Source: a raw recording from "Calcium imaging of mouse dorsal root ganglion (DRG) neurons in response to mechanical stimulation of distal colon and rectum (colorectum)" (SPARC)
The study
The authors keep mouse DRGs connected to the distal colon and rectum (colorectum) ex vivo, in 32–34°C Krebs solution, and image them during mechanical and chemical stimulation of the gut, to characterize colorectal sensory neurons and locate them among thoracolumbar and lumbosacral ganglia.

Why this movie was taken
It is one of many recordings made across ganglia, mice and stimuli, not chosen for what it shows. It films the L5 DRG of a male mouse (20200515, 23.8 weeks, saline group) in widefield. VGLUT2 sensory neurons express GCaMP6f (brighter when calcium rises). The stimulus, read from the file name, is probably graded distension (15 to 60 mmHg); onset times are not recorded. Only a small share of the neurons serve the colon. Top: fluorescence as deposited, reduced in size. Bottom: same field, aligned, each spot's rise over baseline relative to its surroundings (black none, white 4%), lightly smoothed; it hides field-wide changes, and movement, focus shifts or debris can light it up. Rings or crescents there are probably dust. 175 frames over about 35 s (timing inferred from the mouse's other recordings), one in 12 kept, so brief events can be missed. Scale unknown.

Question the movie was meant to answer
Does calcium change in any neurons of this ganglion during the recording, and if so where and when?

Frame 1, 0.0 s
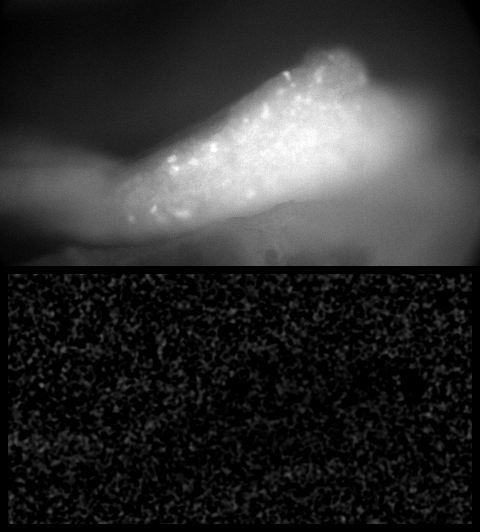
The L5 dorsal root ganglion houses the cell bodies of pseudounipolar sensory neurons, each sending one axon branch to the periphery and one to the spinal cord. In the gut-supplying neurons, wall stretch opens mechanosensitive channels at the endings in the colorectum, and spikes travel along the axon toward the cord. Spikes that also invade the soma open voltage-gated calcium channels there, and GCaMP6f in these VGLUT2 neurons reports that entry by brightening within a fraction of a second and fading more slowly as calcium is cleared. The experiment probably asks which somata respond to graded distension. Few are expected to, since most L5 neurons are known to serve the hindlimb and other somatic targets.

The ganglion now appears quiet. Dozens of somata stand out along its upper flank and toward the tapered end, where it continues into a nerve or root, but steady brightness may reflect strong indicator expression, high resting calcium, autofluorescence or unhealthy, calcium-loaded cells. The diffuse glow in the core is probably out-of-focus neurons and axons, which could mask weak responses. No soma-sized rise over baseline emerges from the fine noise, which looks the same outside the ganglion, so no neuron is detectably active yet.

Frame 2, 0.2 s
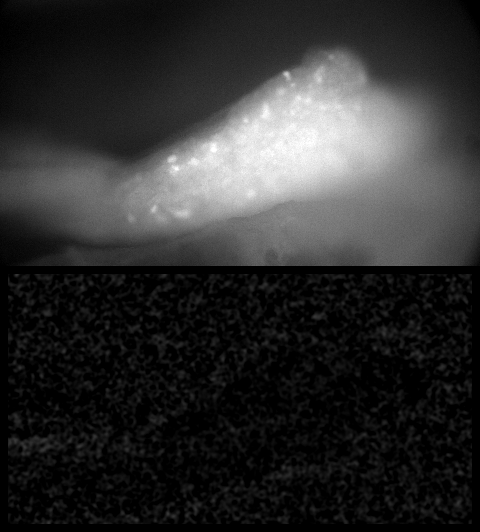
The ganglion stays quiet: no neuron shows a soma-sized calcium rise, and the bright cell bodies along the upper flank and toward the tapered end keep their earlier brightness. GCaMP6f can begin to brighten within 0.2 s of a spike burst, so a strong response starting now could already show, but a single spike or a weak response in a deep soma could be lost in the noise and out-of-focus glow.

The only patterned change is a very faint, diffuse band along the nerve or root beyond the tapered end, with a weaker one near the ganglion's lower border. Axons there could carry calcium signals, but the bands are barely above the noise, follow tissue contours rather than cells, and appear while the tissue holds still, so the light level or scatter is the likelier cause. There is no sign yet that colorectal afferents have been recruited, and whether distension has begun is unknown.

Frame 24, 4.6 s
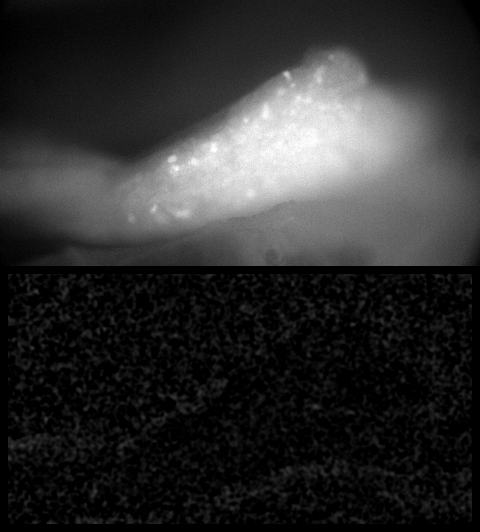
One neuron in the ganglion's bright core has probably fired already. A compact spot emerges there at about 1.4 s, peaks at 2.4–2.8 s roughly 1.5% above its starting level, falls to less than half its strength by 4.0 s and is rising again by 4.6 s. A rise over about a second followed by a slower fall fits a short run of spikes, with pumps and organelles then removing the calcium; GCaMP6f in mouse DRG somata usually returns to baseline within 1–2 s of a spike [PMC6513768]. The rest of the ganglion's neurons show no sustained rise, and the bright somata along the upper flank and near the tapered end keep their brightness.

The faint band along the nerve or root now continues along the ganglion's upper flank, with another along its lower border. These bands trace tissue edges and linger rather than marking separate cells, so light level or slight drift explains them better than axonal calcium. Without an onset time, this first activity could be spontaneous or an early response to distension.

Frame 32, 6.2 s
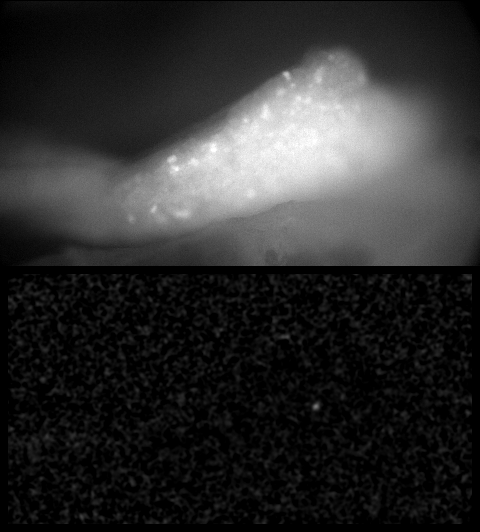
The core neuron is firing again, harder than before. Its compact spot returns at the same place as the 2.4 s rise, climbs from about 4.4 s through 5.4 s and stays clearly above the noise at 6.0–6.2 s. This build-up over more than a second suggests repeated spikes, with each calcium load adding to the last before it is cleared; a single spike would give a quick jump and decay. The rise is only a percent or two, but out-of-focus glow probably dilutes it. Because calcium had not fully cleared from the first run, the two may belong to one uneven spell of firing.

The bands along the nerve or root and the ganglion's borders fade by 6.2 s as the whole field, tissue-free background included, begins to dim by about 3%, so they report a change of light and not axonal calcium. The spot keeps rising through it. A faint streak beside a bright upper-flank soma is probably residual movement. The active neuron could be a colorectal afferent responding to stretch, but spontaneous firing remains possible without an onset time.

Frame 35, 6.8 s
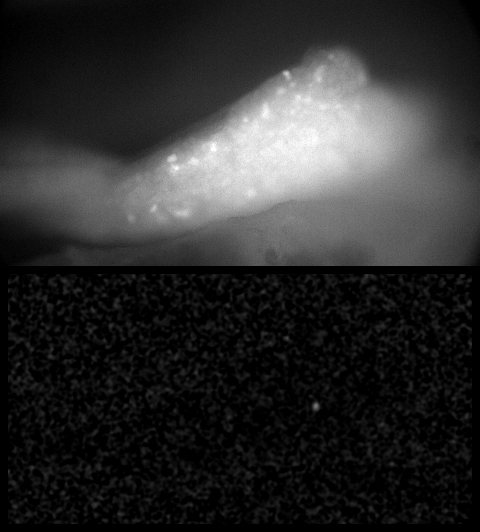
The same core neuron holds its calcium elevated, while no other soma joins it. Its spot stays compact, in place and about equally bright from 6.2 to 6.8 s, so the earlier climb has levelled off into a plateau. The likeliest reason is continued firing, with calcium entry through voltage-gated channels roughly matching removal by pumps, mitochondria and the ER. Slow clearance after a burst that has already ended is also possible, because DRG somata are large and can take seconds to clear calcium, and 0.6 s is too short to separate the two.

The streak beside the upper-flank soma fades into the noise by 6.8 s, which fits residual movement rather than a second responder. Activity confined to one cell fits the sparse colonic supply expected in L5, but it would also fit one spontaneously active neuron; a lasting plateau followed by decline would hint at a maintained stimulus without proving it.

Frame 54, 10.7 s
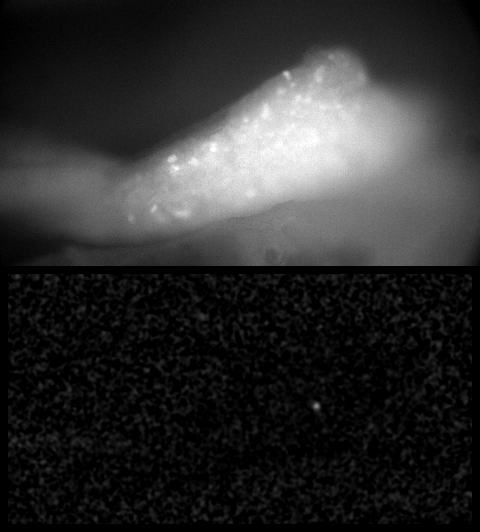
A second neuron has fired briefly while the core neuron stays active. In the rounded lobe at the ganglion's blunt end, a compact spot is absent at 8.0 s, rises to some 6–7% by 8.6–8.8 s, is still far brighter than the core cell at 8.9 s, weak at 9.5 s and lost in the noise by about 10.1 s. This fast rise and decay fits one or a few spikes followed by rapid calcium clearance: single spikes in mouse DRG somata usually raise GCaMP6f by more than 3% [PMC6513768]. Passing debris is less likely because the fading spot stays in place.

The core neuron's calcium does not simply hold: it steps up by about a quarter near 9 s, just as the lobe cell fires, and stays high to about 10.5 s. Slow clearance of one finished burst cannot produce a further rise, so continued firing is the better explanation. The near-coincidence could reflect a shared drive, but with two cells it may be chance. The two patterns resemble slowly and rapidly adapting afferents, yet without stimulus timing neither cell can be assigned to the colon.

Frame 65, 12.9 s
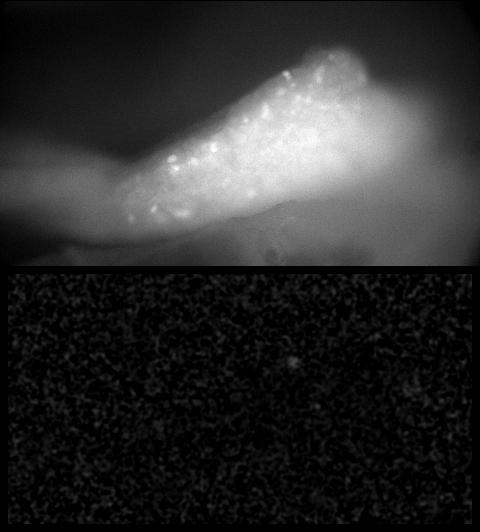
The core neuron has probably slowed or stopped its firing, so its soma is now clearing calcium. Its spot begins to weaken from about 10.7 s, is near half its peak by 12.1 s and is only modestly above the noise by 12.9 s. A fall spread over more than two seconds is slower than the lobe neuron's, which dropped in about one; it fits spikes that thinned out before ceasing, or slower clearance after a long calcium load. Adaptation, stimulus release or the end of a spontaneous train could each explain it.

A third neuron is probably starting to fire as the core cell declines. A weaker, broader spot appears by 12.1–12.5 s among the bright somata near the base of the rounded lobe and persists at 12.9 s. Its blur suggests a deeper soma, but a slight local focus shift could also light it. The faint band along the nerve or root returns at 10.7 s and disappears at 12.9 s as the whole field brightens and dims, so it reports the light level; the new spot appears between those two steps.

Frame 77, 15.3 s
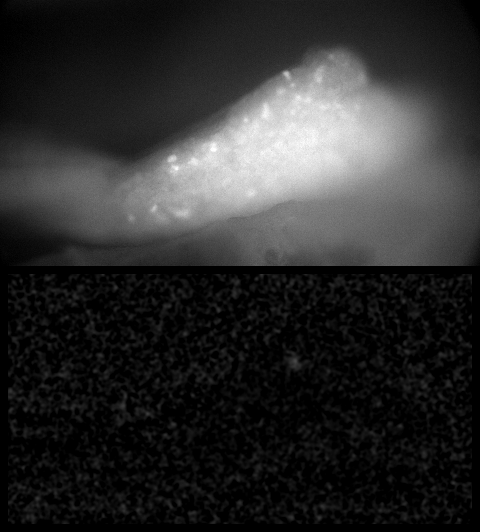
The third neuron, near the base of the rounded lobe, probably keeps its calcium raised by continued firing, while the core neuron clears its remaining load. The third cell's blurred spot stays in place and strengthens to about 1% over its surroundings by 14–15 s, nearly three seconds after it appeared. Repeated spikes could sustain this, as in the core cell, but slow clearance in a large soma is also possible, and a lasting focus shift among these bright somata is not excluded.

The core neuron's signal fades into the noise by about 14 s and does not return by 15.3 s, so it takes more than three seconds from its first weakening to clear. Diffuse glows at the out-of-focus blunt end and along the nerve or root lack cell-like outlines and mostly follow the dimmer light level, and a faint streak where the ganglion tapers appears only at 15.3 s; none reads as neural calcium. Activity remains confined to single cells, with no sign of group recruitment.

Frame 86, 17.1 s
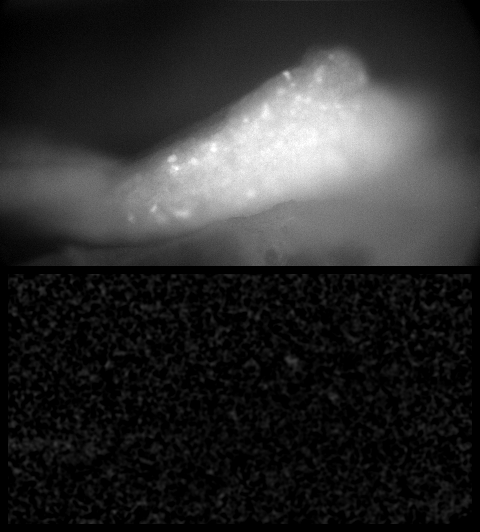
The third neuron, near the base of the rounded lobe, still has raised calcium but is slowly losing it, and it remains the only cell with a clear, lasting signal. Its spot stays in place through 17.1 s, about 4.6 s after it appeared, by when it has slipped about a quarter below its peak. One finished burst would probably have faded much further, since GCaMP6f in these somata usually clears within 1–2 s of a spike [PMC6513768], so low-rate and thinning spikes are more likely. Slow clearance in this particular soma or a lasting local focus change still cannot be ruled out.

The core neuron shows at most a faint hint near 16.5–16.9 s, and the briefly active lobe neuron stays silent. A fainter speck deeper in the blunt half appears at 17.1 s, too weak and too brief to count as another responder. The glow along the nerve or root jumps from its middle to its lower edge just as the whole field brightens at 17.1 s, so it tracks the light and not axonal calcium, while the third neuron's spot barely changes.

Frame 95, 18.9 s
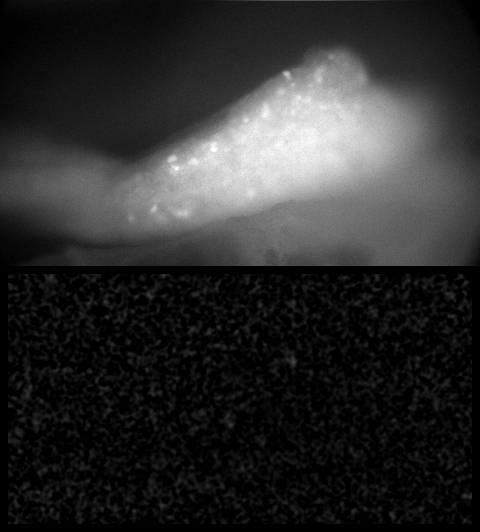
The core neuron has probably fired again, briefly. Its compact spot reappears at its former place by 17.7 s, is plain at about 17.9 s and gone by 18.5–18.7 s. A rise this small and this short fits one or a few spikes after some four seconds of quiet, so the cell had not fallen silent for good.

The third neuron, near the base of the rounded lobe, keeps its calcium slightly raised, about six seconds after it appeared, but continues its slow decline and by 18.9 s is little more than half as bright as at its peak. Thinning spikes would let pumps and organelle uptake outpace calcium entry bit by bit; an abrupt end to firing is not seen.

The glow along the nerve or root lingers through 18.7 s and vanishes at 18.9 s as the whole field dims, which reports light and not movement or axons. The speck deeper in the blunt half does not persist, so it was probably noise, and other faint specks at 18.9 s are too weak to count. No new neuron is clearly recruited.

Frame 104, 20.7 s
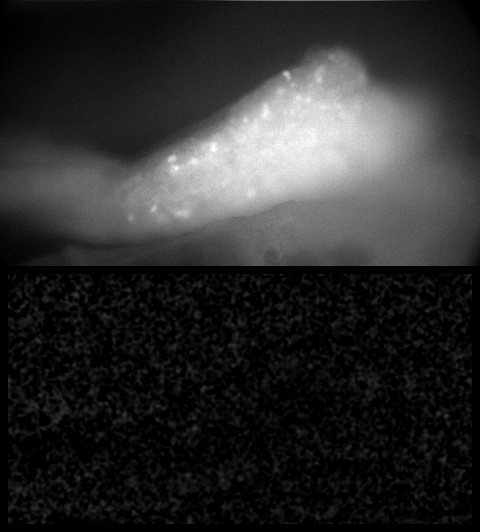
Activity is shifting from one deep site to another, though both signals are faint. The third neuron, near the base of the rounded lobe, goes on clearing its calcium: its spot is faintly detectable at 19.3–19.5 s and by 20.7 s is down to about two-fifths of its peak, close to the noise. A fade this drawn out suggests firing that thins gradually, although slow clearance in a deep soma would look similar.

Meanwhile a diffuse brightening, barely above the noise, begins in the blurred shoulder of the blunt end from about 19 s and grows through 20.7 s. It may be a deep neuron starting to fire, but it is still too weak and spread out to be sure.

The weak glow along the nerve or root comes and goes without matching either site and shows no distinct axons. The core neuron and the briefly active lobe neuron stay silent. There is no sign of several afferents being recruited at once, and whether any stimulus has started or ended is unknown.

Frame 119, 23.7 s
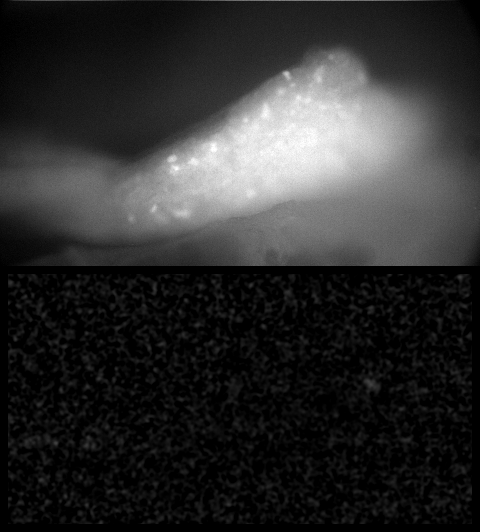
A fourth neuron, in the blurred, bright shoulder of the blunt end below the rounded lobe, has probably begun to fire. A diffuse hint there at 20.7–21.3 s becomes a compact spot by 21.7 s, which stays in place with some flicker and is strongest, near 0.9% over its surroundings, at about 23 s. Such a gradual build-up lasting two seconds or more fits repeated spikes, with calcium entering the soma at least as fast as it is removed, much like the core neuron's earlier climb and unlike the lobe neuron's brief burst. The rise is small, perhaps because a deep soma's signal is diluted by out-of-focus fluorescence. The third neuron meanwhile finishes clearing, its last trace fading by 23.7 s.

The field's light level is steady from 20.7 s until it steps up at 23.7 s, when the glow along the nerve or root returns at its lower edge. The spot builds well before that step, so the light does not explain it; a local focus change remains possible. Activity still moves among single cells, which gives no sign of a distension step recruiting several afferents together.

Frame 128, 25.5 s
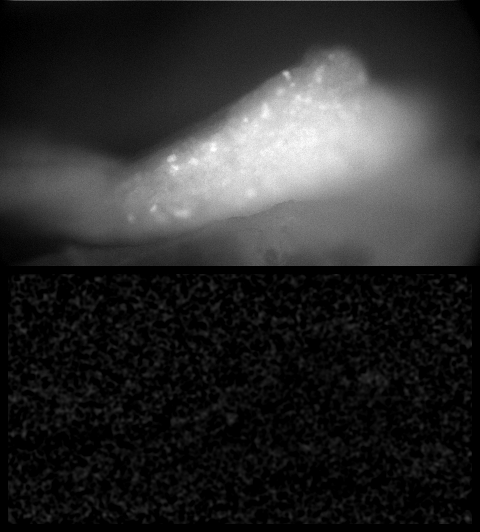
The fourth neuron, in the blunt-end shoulder, is probably firing somewhat less but has not stopped. Its spot stays in place through 24.3 s, loses about a quarter of its strength, flickers around that level and looks more spread out by 25.3–25.5 s. If spikes become sparser, calcium entry settles at a lower balance with pumps and organelle uptake. The spreading of the patch could also mean a slight focus change over a deep cell.

The core neuron probably fires again too. Its compact spot flickers up at its old position at about 24.1–24.5 s, is lost by 25.1 s and is faintly hinted at again by 25.5 s. This resembles its brief return near 17.9 s and suggests intermittent, low-rate spiking after its long spell, though the signal is only just above the noise.

The glow along the nerve or root strengthens at 24.1–24.5 s and is gone by 25.3 s, in step with the whole field brightening and dimming, so it is not axonal calcium. A weak streak at 25.3–25.5 s is too faint to interpret.

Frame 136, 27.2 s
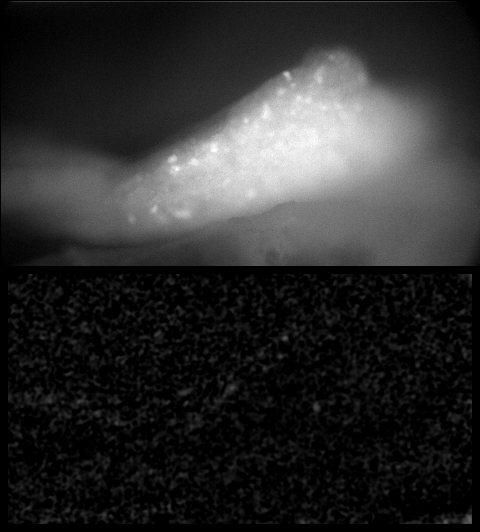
The core neuron has probably fired once more, its strongest return since the long spell. Its compact spot shows from about 25.7 s, flickers and is clear at 26.7–27.2 s, in the same place as before and at roughly half its earlier peak. The stepwise build-up over more than a second suggests several spikes adding calcium faster than it is removed.

The fourth neuron, in the blunt-end shoulder, is losing calcium. Its patch is still diffuse at 25.7 s, dwindles after 26.5 s and by 27.0–27.2 s is about half as strong as at its peak and close to the noise. This drawn-out fade, unlike the lobe neuron's quick drop, fits firing that thins out, although slow clearance in a deep soma would look similar.

Some caution is needed, because the tissue jitters slightly in this interval: thin streaks and specks appear along the upper flank and beside its bright somata. The core spot's brightness does not follow those shifts overall, and it falls where this cell has fired before, which favours calcium.

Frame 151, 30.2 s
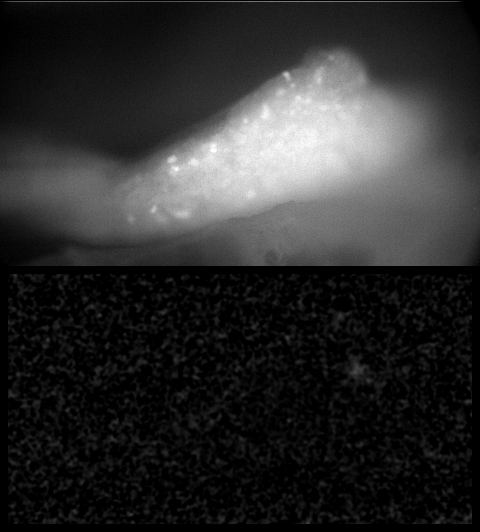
A deep neuron, or a tight cluster, has probably begun firing in the blunt half, where the rounded lobe meets the blurred shoulder. A diffuse patch appears there by 27.6–27.8 s, strengthens to about 1% by 28.8 s and holds with slight flicker through 30.2 s. More than two seconds of raised calcium suggests repeated spikes sustaining entry against clearance. The patch is broader than the core neuron's spot, as scattered light from a deep soma would be, though several neighbouring cells could also contribute. It lies well away from the third neuron and next to the fourth, but centred apart from it; a smaller glow on the fourth neuron's side at about 28.4–29.8 s may mean that this cell fires again beside it.

The core neuron's calcium declines over about two seconds and its spot is lost by 29 s, as after its earlier runs. The streaks by the upper-flank somata linger and then weaken by 30.2 s while the patch persists; the tissue still jitters slightly, so a local focus change is not excluded. A faint hint in the lobe is too weak to count.

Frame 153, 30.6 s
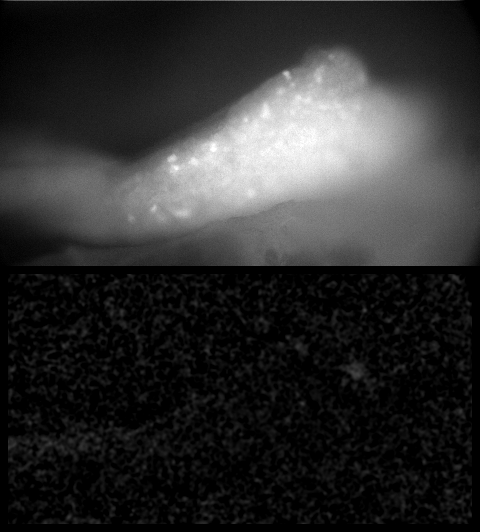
The deep neuron or tight cluster where the rounded lobe meets the shoulder keeps its calcium raised, now close to three seconds after it first appeared. Its patch holds its place and strength from 30.2 to 30.6 s with no clear decay, so continued spiking that balances clearance remains the likeliest cause, although 0.4 s adds little against slow clearance in a large soma.

In this short interval the whole field brightens by about 3%, bringing back the glow along the nerve or root, and the tissue slips slightly, yet the patch stays the same. That separates it from both the light and the movement and makes local calcium more credible. The glow is a diffuse band following the tissue, not distinct axons.

No further neuron is clearly recruited. The faint hint in the lobe fades by 30.6 s, and a weak spot near the bright somata at the lobe's base appears only in that frame, too briefly to show renewed firing there.

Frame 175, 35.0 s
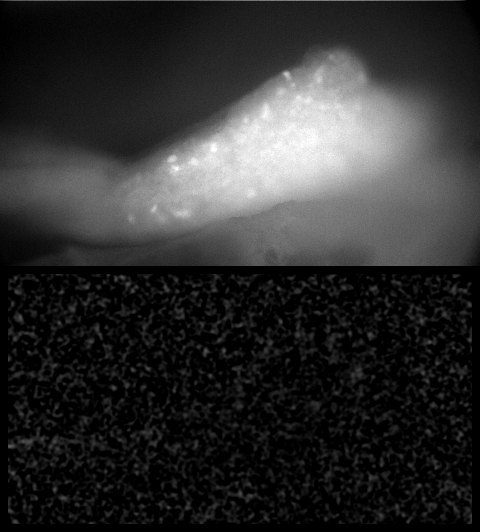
The deep neuron or tight cluster where the rounded lobe meets the shoulder still has raised calcium at 34.2 s, more than six seconds after its patch appeared, but it is gradually clearing. The patch keeps its place while losing about a third of its peak strength by the end. Spikes that thin out, with removal by pumps and organelles slowly outpacing entry, explain this better than one burst, because GCaMP6f in these somata usually clears within 1–2 s of a spike [PMC6513768]. The last frame is noisier across the whole field, so its still fainter patch does not establish that firing has stopped. The neighbouring shoulder neuron fades toward baseline, and the core neuron stays silent.

The glow along the nerve or root stays on, with flicker, while the field is brighter, as the light level would predict. A faint speck near the upper-flank somata at 32.8–33.6 s does not last. The recording thus ends with probable activity scattered among a few neurons, sometimes overlapping but never a group rising together; without stimulus timing, colorectal responses cannot be separated from spontaneous firing.

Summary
L5 sensory neurons carry spikes from peripheral endings toward the cord. Spikes that invade the soma open voltage-gated calcium channels, and GCaMP6f brightens until pumps and organelles clear the calcium. Most of the ganglion stayed quiet; activity was scattered among a few sites, some overlapping in time.

- Core neuron: it brightened first at 1.4–4 s, climbed again from 4.4 s, peaked near 9–10.5 s and faded by about 14 s. It returned briefly near 17.9 and 24.3 s and more strongly at 25.7–29 s.
- Rounded-lobe neuron: it brightened strongly at 8.6–8.9 s and cleared by about 10.1 s, as after one or a few spikes.
- Neuron at the lobe's base: it rose from about 12.1 s, peaked at 14–15 s and declined slowly until about 23.7 s.
- Blunt-end shoulder neuron: it rose from about 19 s, peaked near 23 s and fell to about half by 27 s, with a possible second rise at 28.4–29.8 s.
- Deep cell or cluster between lobe and shoulder: it was raised from about 27.6 s, and had lost about a third of its peak by 34.6 s.

The glow along the nerve or root mostly followed abrupt whole-field steps in light, seen in tissue-free background too, so it is not axonal calcium.

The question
The movie answers it partly. Calcium very probably rose in two neurons: the core neuron, whose compact spot is absent at 0.0 s and clear at 6.8 s, and the rounded-lobe neuron, brightest at 8.6–8.9 s. Three weaker, blurred signals are probable: near the lobe's base (14–15 s), in the shoulder (23 s) and in the deep patch (28.8 s onward). The light steps do not explain them, and all three sites brighten again in another recording of this ganglion, taken at the same focus during mucosal shear with less movement; local focus changes are still not fully excluded. Shoulder and deep patch are adjacent but separately centred. Without stimulus times, nothing here shows whether any neuron serves the colorectum or fired spontaneously. In an earlier study with this kind of preparation only 7 of 791 colorectal afferents lay in L5 [PMC6513768], so most of these are not safely assumed to be colonic. Weak or brief responses may have been missed.

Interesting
1. The core neuron fired a long spell and then returned irregularly, and its calcium took more than three seconds to fade, whereas the lobe neuron cleared in about one. They could be slowly and rapidly adapting afferents, or differ in spontaneous firing or calcium buffering. The contrast is fairly certain; its cause is not. The core site also brightens in the mucosal-shear recording, which would fit spontaneous firing. Repeated, timed distensions with soma recordings and unstimulated periods would separate these.

2. All the detected activity lay in the blunt half, and the later weak sites were close together. This could reflect grouped afferents, coupling through satellite glia, or simply better focus there. Confidence is low, with so few cells. Retrograde tracing from the colorectum, imaging at several depths and gap-junction blockers would test it.

3. The bright somata on the upper flank and near the tapered end showed no convincing rise; flickers beside one flank soma partly followed tissue shifts. They may be unstimulated somatic afferents, calcium-loaded damaged cells, or autofluorescent. Their lack of a detectable response is fairly clear; the reason is unknown. Nerve stimulation or high potassium, a viability dye and imaging in indicator-negative ganglia would distinguish these.

